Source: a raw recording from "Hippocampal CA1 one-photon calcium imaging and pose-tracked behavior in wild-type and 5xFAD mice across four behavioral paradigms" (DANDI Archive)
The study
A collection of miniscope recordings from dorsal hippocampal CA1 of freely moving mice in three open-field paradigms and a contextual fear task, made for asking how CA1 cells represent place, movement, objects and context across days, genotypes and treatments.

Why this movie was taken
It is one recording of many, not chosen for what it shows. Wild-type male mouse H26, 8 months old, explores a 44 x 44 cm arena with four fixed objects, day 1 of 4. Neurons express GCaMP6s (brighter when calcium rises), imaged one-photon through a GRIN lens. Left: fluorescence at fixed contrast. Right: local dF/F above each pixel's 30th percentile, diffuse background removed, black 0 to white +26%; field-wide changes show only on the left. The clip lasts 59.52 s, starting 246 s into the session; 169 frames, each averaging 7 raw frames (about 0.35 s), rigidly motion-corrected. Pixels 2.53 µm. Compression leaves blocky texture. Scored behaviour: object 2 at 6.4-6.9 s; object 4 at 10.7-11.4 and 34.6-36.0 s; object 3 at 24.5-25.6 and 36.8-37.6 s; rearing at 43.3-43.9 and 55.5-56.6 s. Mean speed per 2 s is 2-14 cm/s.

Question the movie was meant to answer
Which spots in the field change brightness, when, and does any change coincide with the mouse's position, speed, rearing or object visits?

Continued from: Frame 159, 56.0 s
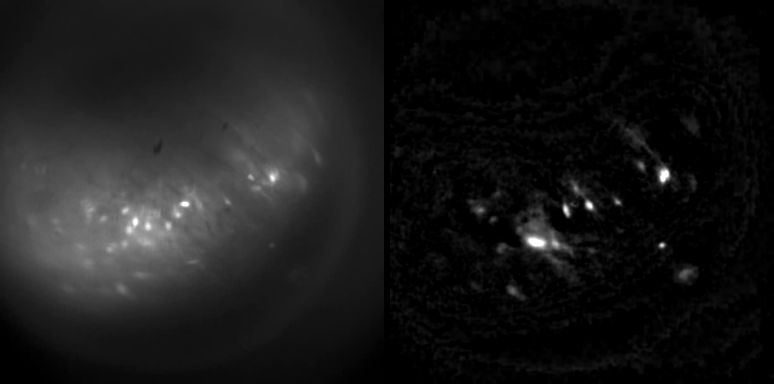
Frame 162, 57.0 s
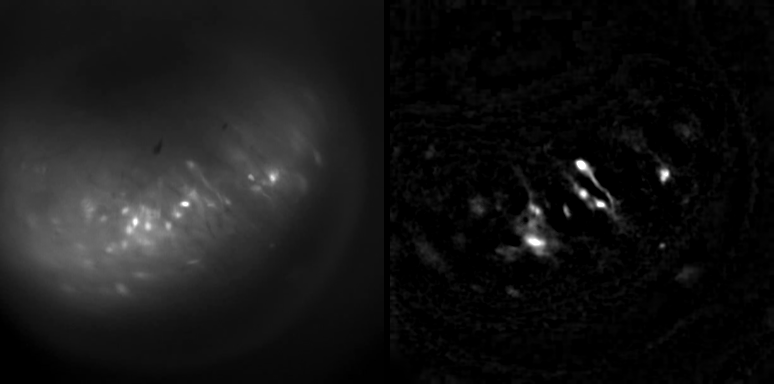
CA1 recruits a new, strongly firing neuron as the second rear ends at 56.6 s. Between 56.3 and 56.7 s, a soma on the arc's inner side, beyond the cluster's near edge, goes from dark to saturating dF/F and fills a tapering, kinked process toward the outer side, clear in raw fluorescence too. By 57.0 s fine endings fan from its tip. A burst with back-propagating spikes into a dendrite probably explains this. The trunk looks apical, but the soma's displaced position leaves cell type open.

Beside it, a soma lights by 56.7 s and another by 57.0 s, while the slender near-edge cell peaks around 56.3 s and fades. In the cluster, a smaller soma gains an inner-side process at 56.7 s; the outer-side soma stays saturated past the rear. This turnover at the bout's end fits a posture, speed or place change equally well.

The far-arc process dims before its soma. The isolated source outside the layer also dims while these bursts build, weakening the idea that local pyramidal firing recruits it.

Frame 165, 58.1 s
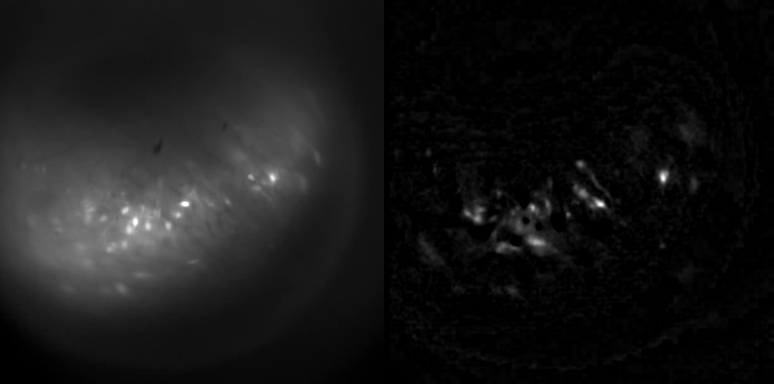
CA1 winds down from the burst around the second rear, with a smaller handover and no scored behaviour. The displaced inner-side neuron falls from saturation to weak in about a second: its soma and kinked trunk dim together and both are faint at 58.1 s. This fits firing that stopped around the rear's end, followed by GCaMP6s decay. The fine endings near its tip are still lit at 57.4 s and fade by 58.1 s, no earlier than the soma, although some may belong to the active cell beside them. Dendrites clearing before the soma, noted earlier, is therefore not universal; a thick trunk may clear calcium more slowly than thin branches.

In the adjacent pair, the outer soma stays bright while its neighbour fades, so it probably keeps firing. The cluster's outer-side soma also declines, leaving haze. A slender cell with an inner-side process lights by 57.4 s and is fading by 58.1 s, while a group on the cluster's opposite side builds from 57.7 s.

Two dark holes in the haze match somata brightest in raw fluorescence, again favouring clipping or high baseline over inhibition. The far-arc soma persists.

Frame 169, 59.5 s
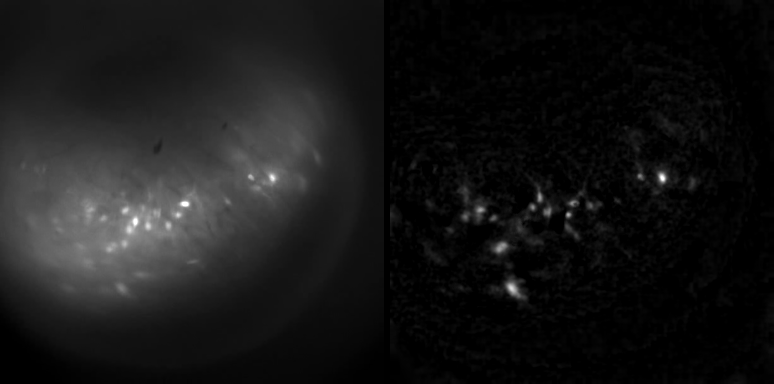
CA1 ends the clip by swapping the cells left from the second rear for a dispersed set, with no visit or rearing scored. The displaced inner-side neuron's trunk is gone by 58.8 s, the bright soma in the adjacent pair becomes weak and patchy by 59.5 s, and the cluster's outer-side haze fades, taking the contrast of its dark holes with it.

Meanwhile a source at the outer edge, faint at 58.1 s, climbs to a strong signal by 58.8 s and keeps rising to the end, probably through continued firing; its position matches the 19.8 s outer-edge cell. A slender cluster soma fills a long inner-side process by 59.2 s, which then dims before the soma, and another outer-side soma strengthens by 59.5 s. The far-arc soma persists.

Over the minute, small groups turn over both with and without scored behaviour. The number of active spots does not follow mean running speed, and visits to the same object, like the two rears, recruit mostly different cells. One or two events per behaviour still cannot establish tuning, and zone scoring is too coarse to map place fields.

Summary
CA1 pyramidal neurons fire sparsely, driven by CA3 and entorhinal input. Their bursts admit calcium, and GCaMP6s reports it with a decay that outlasts the spikes. Over this minute, small sets of cells along the arc took turns, usually within one to a few seconds. Strong bursts filled processes on one or both sides of a soma (about 1, 9 and 17 s), probably through back-propagating spikes. Some activity lasted longer: a cluster-side neuron stayed near saturation from 21.6 to about 26.6 s, another dominated from 25.9 to about 30 s, and a far-arc soma ramped from 36 s and stayed elevated to the end. One cluster neuron with a forked dendrite probably fired three times (14.2, 31.9, 50.0 s). Many cells lit together at 42.2 s before the first rear. Activity then narrowed to a tight group that faded by 47.5 s. After a lull near 48.9 s, the near-edge cells, the cluster's outer side and an inner-side neuron were recruited in turn, the last two around the second rear. A dispersed set closed the clip.

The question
Partly answered. The spots that change, and when, are clear: the cluster's outer side (21.6, 51.4, 56.0 s), its near edge (43.6, 51.4, 53.5 s), the far arc (17.0, 36-59.5 s) and the outer edge (19.8, 59.5 s). New activations are denser during visits (about 3.3 per second against 1.7 otherwise) and rears (5.2 against 1.7), but these bouts total only a few seconds, and adding the second before each visit removes the visit excess. The cells do not repeat: the two object 4 visits, the two object 3 visits and the two rears each recruit mostly different sources, several bursts begin before contact, and similar bursts occur without scored behaviour. The number of active spots does not follow mean speed over 2 s. Some episodes fit a zone, such as the neuron dominating within one centre-zone stay (24.7-32.3 s), but single passes cannot show place tuning. Whole-field raw fluorescence rose around both rears, to 12% above its median at the first. It also rose at this mouse's one scored rear on day 4, but not at another mouse's rear. Because the unlabelled rim brightened too, it may be pooled activity, blood volume or movement.

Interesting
The far-arc soma stays elevated for over 20 s, through centre, wall and corner, several speeds and two rears, which argues against a single place field. The same soma, recognisable on day 4, is again silent at first and then elevated for about 40 s, so it switches between states and is not simply an unhealthy bright cell. It could be an interneuron or a state-dependent cell. The persistence is clear; the cause is not. Test it over whole sessions against speed and position, and by cell-type labelling.

A compact source well outside the layer switches on by 50.0 s, fades, then rebrightens at 56.0 s, with a hazy source about 95 µm beyond it following almost exactly. The two may be parts of one cell, possibly an interneuron, or share input. At 51.4 s a fine branch from the near-edge soma appears to reach it, but may only overlap in projection. Confidence is low. Interneuron-specific labelling and two-photon imaging would help, with paired recordings in slices to test a connection.

Processes sometimes fade before their somata (17-18, 29-30, 54-56 s), but the fork at 32 s and the thick trunk at 58 s dimmed in step with theirs. Branch diameter may set calcium clearance; overlap and visibility limits could also explain it. Confidence is moderate to low. Fast two-photon imaging of single cells with simultaneous spike recording could test this.

